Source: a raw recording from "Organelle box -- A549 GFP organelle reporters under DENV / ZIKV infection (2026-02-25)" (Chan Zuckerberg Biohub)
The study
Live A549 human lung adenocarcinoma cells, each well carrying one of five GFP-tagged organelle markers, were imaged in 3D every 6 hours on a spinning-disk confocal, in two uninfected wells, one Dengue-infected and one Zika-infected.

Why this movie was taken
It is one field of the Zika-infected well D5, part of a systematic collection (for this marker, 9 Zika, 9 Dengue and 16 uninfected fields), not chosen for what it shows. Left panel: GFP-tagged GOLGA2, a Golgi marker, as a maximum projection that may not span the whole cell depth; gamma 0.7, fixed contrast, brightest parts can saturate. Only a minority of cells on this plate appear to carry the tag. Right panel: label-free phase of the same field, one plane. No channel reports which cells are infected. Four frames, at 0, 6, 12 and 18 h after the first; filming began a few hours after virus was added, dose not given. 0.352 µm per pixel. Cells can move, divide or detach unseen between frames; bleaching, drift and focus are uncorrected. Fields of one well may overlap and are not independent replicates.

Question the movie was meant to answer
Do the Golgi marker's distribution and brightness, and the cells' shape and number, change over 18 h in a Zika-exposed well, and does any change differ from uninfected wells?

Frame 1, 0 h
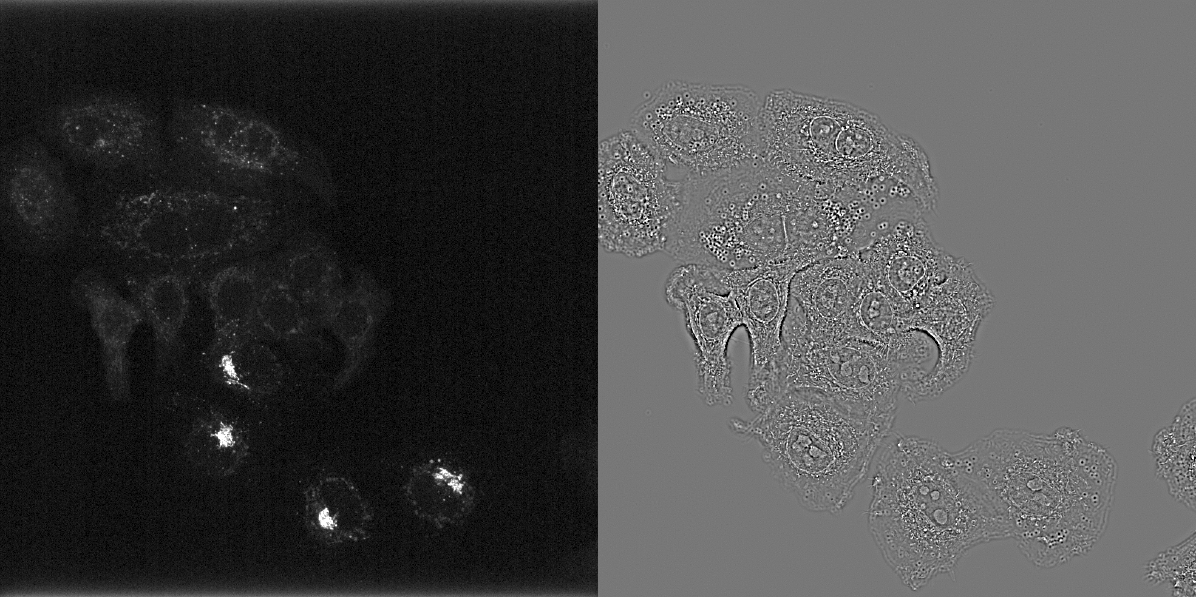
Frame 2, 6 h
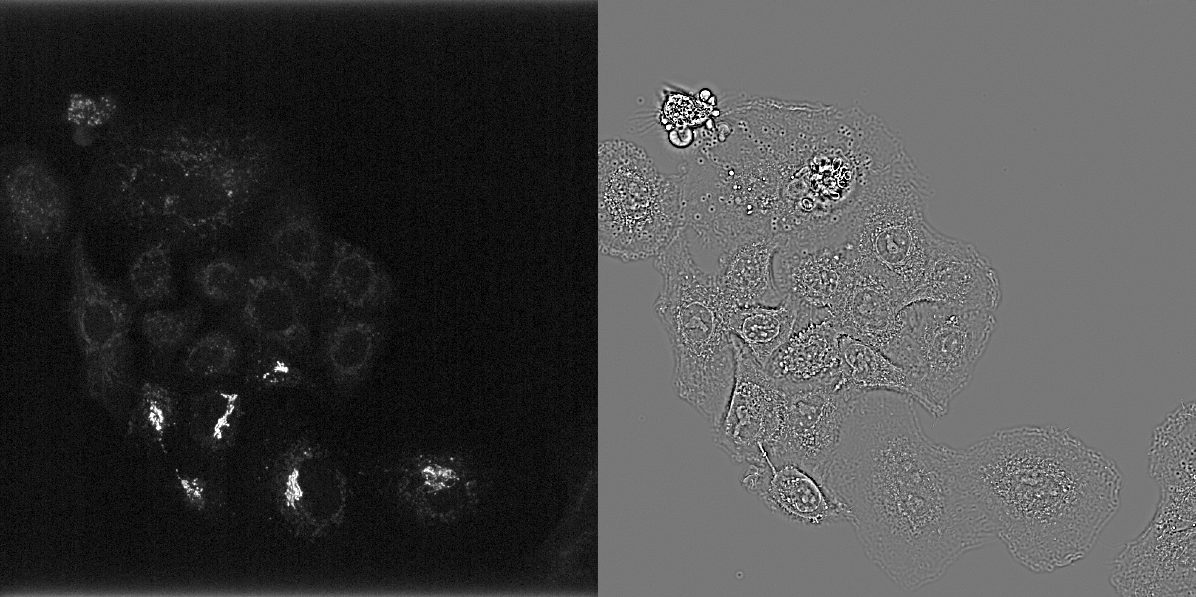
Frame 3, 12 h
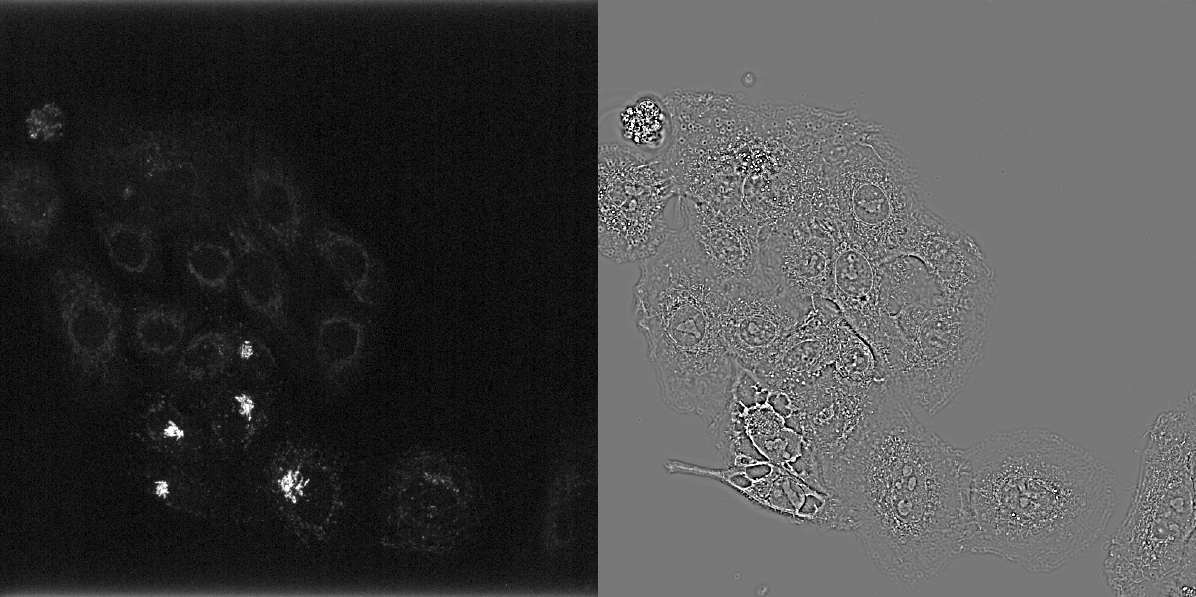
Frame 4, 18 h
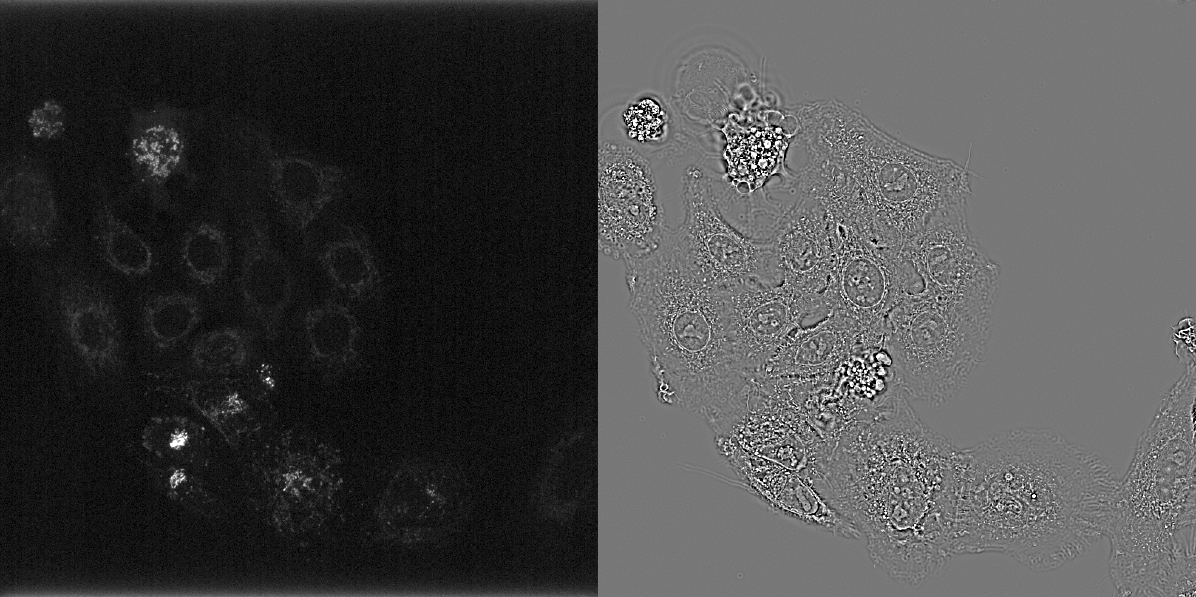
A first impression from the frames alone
Two neighbouring non-dividing cells pass through a similar Golgi-loosening sequence about one frame apart. Seen: the right flat cell has a compact Golgi at 0 h, a loose network at 6 h and only faint grains at 12 and 18 h. The left flat cell is compact at 0 h, stretched at 6 h, frayed at 12 h and scattered and dim at 18 h, so it resembles its neighbour about 6 h earlier. Both stay attached and spread. Inference: this may be a staged Golgi disassembly with a different start in each cell, as asynchronous infection or local spread could produce. Stress, G2 unlinking of the ribbon or coincidence could also explain it. Two cells cannot establish a sequence, and infection is unmarked.

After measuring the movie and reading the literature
Golgi marker fades cell by cell, Zika-exposed field
In one Zika-exposed field, two of two neighbouring flat cells that stayed attached and did not divide lost most of their bright Golgi marker signal at different times, while tagged cells in two uninfected fields mostly kept theirs; whether the virus caused it was not tested.

What cannot be tested comes first. Nothing marks infection, and the three other infected fields opened hold no brightly tagged living Golgi, so neither a viral cause nor repetition could be tested. The direct comparison, 2 of 2 fading flat undivided cells against 0 of 1 control cell, is not significant (p = 0.33).

What is seen is clear. The Golgi of a resting cell is a compact ribbon beside the nucleus, and two touching flat cells lose theirs without dividing or detaching. The right ribbon opens into a bright net at 6 h and is a faint arc with grains at 12 and 18 h. The left one elongates, frays at 12 h while still fully bright, and is scattered and dim at 18 h. The brightest 150 pixels run 123, 96, 25, 20 on the right and 140, 131, 133, 48 on the left. The delay is about 9-10 h rather than 6 h and rests on one declining interval.

The right Golgi collapses while the left is unchanged and the four other tagged Golgi rise, hold or dim mildly, so focus or bleaching of the whole field is not the cause. Total signal falls by 69% on the right, but the outer cytoplasm brightens slightly, as does the left cell's centre. A maximum projection undercounts thinly spread signal, so how much marker is lost and how much is spread out stays open.

In two uninfected fields, one flat undivided cell keeps a bright Golgi for 18 h and a second probably from 6 h. Control Golgi do loosen while bright, and a mitotic one breaks up and is restored by 12 h in its presumed daughters. Loosening alone is ordinary; lasting dimming without division is not matched there. At 18 h, 4 of 6 tagged Golgi in the Zika-exposed field are dim against 3 of 22 control objects (p = 0.02), with non-independent cells and a cut chosen afterwards. One of the four lies beside a dying cell.

An individually timed, infection-associated Golgi stress or cytopathic response is the likeliest reading, at about even odds. General stress and falling tag expression remain. A shared staged programme is only suggested by two cells, and spread between them cannot be examined.

The record has no paper. The nearest paper opened shows dispersed GM130 in fixed Zika- and Dengue-infected cells at 48 h, with raised GOLGA2 mRNA; another finds GM130 still present around the viral compartment at 24 h. Stress-driven GM130 degradation is also known. What is left as new is only the live order, loose then dim, in two cells of unknown infection status. Viral staining at the end of filming, a second Golgi marker and 10-20 minute full-depth imaging would decide.

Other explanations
1. General stress or early cell death not specific to virus (about 28%). FOR: dead or dying cells nearby, granular L at 18 h, blebbing beside an upper-pair Golgi. AGAINST: R remains flat and attached at least 6 h after collapse; not seen in the 2 control fields. Overlaps with the best explanation, since infection can kill cells.
2. Normal variation or G2 unlinking (about 9% for the whole sequence, probably enough for loosening alone). FOR: uninfected cells show a loose, fully bright net and a frayed crescent before an apparent division. AGAINST: these stay bright (134, 135); a mitotic control Golgi falls to 47 in a rounded cell and its two presumed daughters are 117 and 109 by 12 h, while R never rounds in a sampled frame and stays faint.
3. Falling tag expression (about 7%). FOR: total falls; tagging is heterogeneous. AGAINST: no division to dilute it, and shape changes too. Not excluded without a second marker.
4. Focus, projection or bleaching (about 6%). Focus or bleaching of the whole field is unlikely: neighbours in the same frames stay bright, and R's puncta are resolved at 12 h. The projection can exaggerate dimming: signal spread thinly through depth is undercounted, and it may miss depth. It cannot easily create the loss of the compact ribbon in a flat cell, but it could turn redistribution into apparent loss.

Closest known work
NEAREST OPENED: PMC8648732. SAME: DENV and ZIKV convert compact GM130 to diffuse staining in NS1-stained cells, called a Golgi stress response; recombinant NS1 is enough. DIFFERS: fixed at 48 h, Vero, BHK-21, C6/36; GOLGA2 mRNA raised; no per-cell time course and no marker loss in the passages read. LEFT AS NEW: only the live order in single cells (loose while bright, then dim), in 2 cells of unknown infection status.
- PMC6972958 (selected passages): SAME - Golgi stress causes proteasomal GM130 degradation and dispersal, with A549 dispersal data. DIFFERS - drugs or knockdown, no virus.
- PMC8435300 (selected passages): SAME - Golgi barely visible in ZIKV-infected cells. DIFFERS - glioblastoma, electron tomography.
- PMC8699624 (selected passages): SAME - Golgi reorganised in ZIKV infection. DIFFERS - GM130 remains, at the core of and around the viral compartment at 24 h; fixed SNB19 cells. Partly against marker loss.
- PMC13288479 (searched for Golgi/GM130, no match): ZIKV in A549, aggresomes.
- PMC9640912, PMC7600424 (abstracts only): live single-cell imaging of the ER in dengue, and ER and Golgi in enterovirus infection. Not ZIKV Golgi.

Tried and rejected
- Mask solidity and object count were unreliable because small satellites enlarge the hull; brightness and above-threshold signal were used.
- Automatic detection misses R from 12 h at the stricter cut and picks up dead untagged cells, so L and R were measured at hand-set centres and dead debris set aside by eye.
- Corrected on recheck: an earlier statement that pixels outside the bright core do not gain was too strong; the outer ring gains slightly. A statement that four other Golgi stay bright from 6 to 12 h was too strong; two decline mildly.
- Dropping the 3 low control objects gives p = 0.001, but that exclusion was made after looking and is not relied on.
- Bleaching: 90th-percentile signal goes 27.5 to 25.2 in this field and falls 22-30% in the two controls; too small and too uniform to explain R.
- Loosening as a sign of infection rejected: it occurs in uninfected cells.
- Sibling concordance (upper pair fades, lower pair does not) noticed but not claimed; lineage is inferred from four frames.

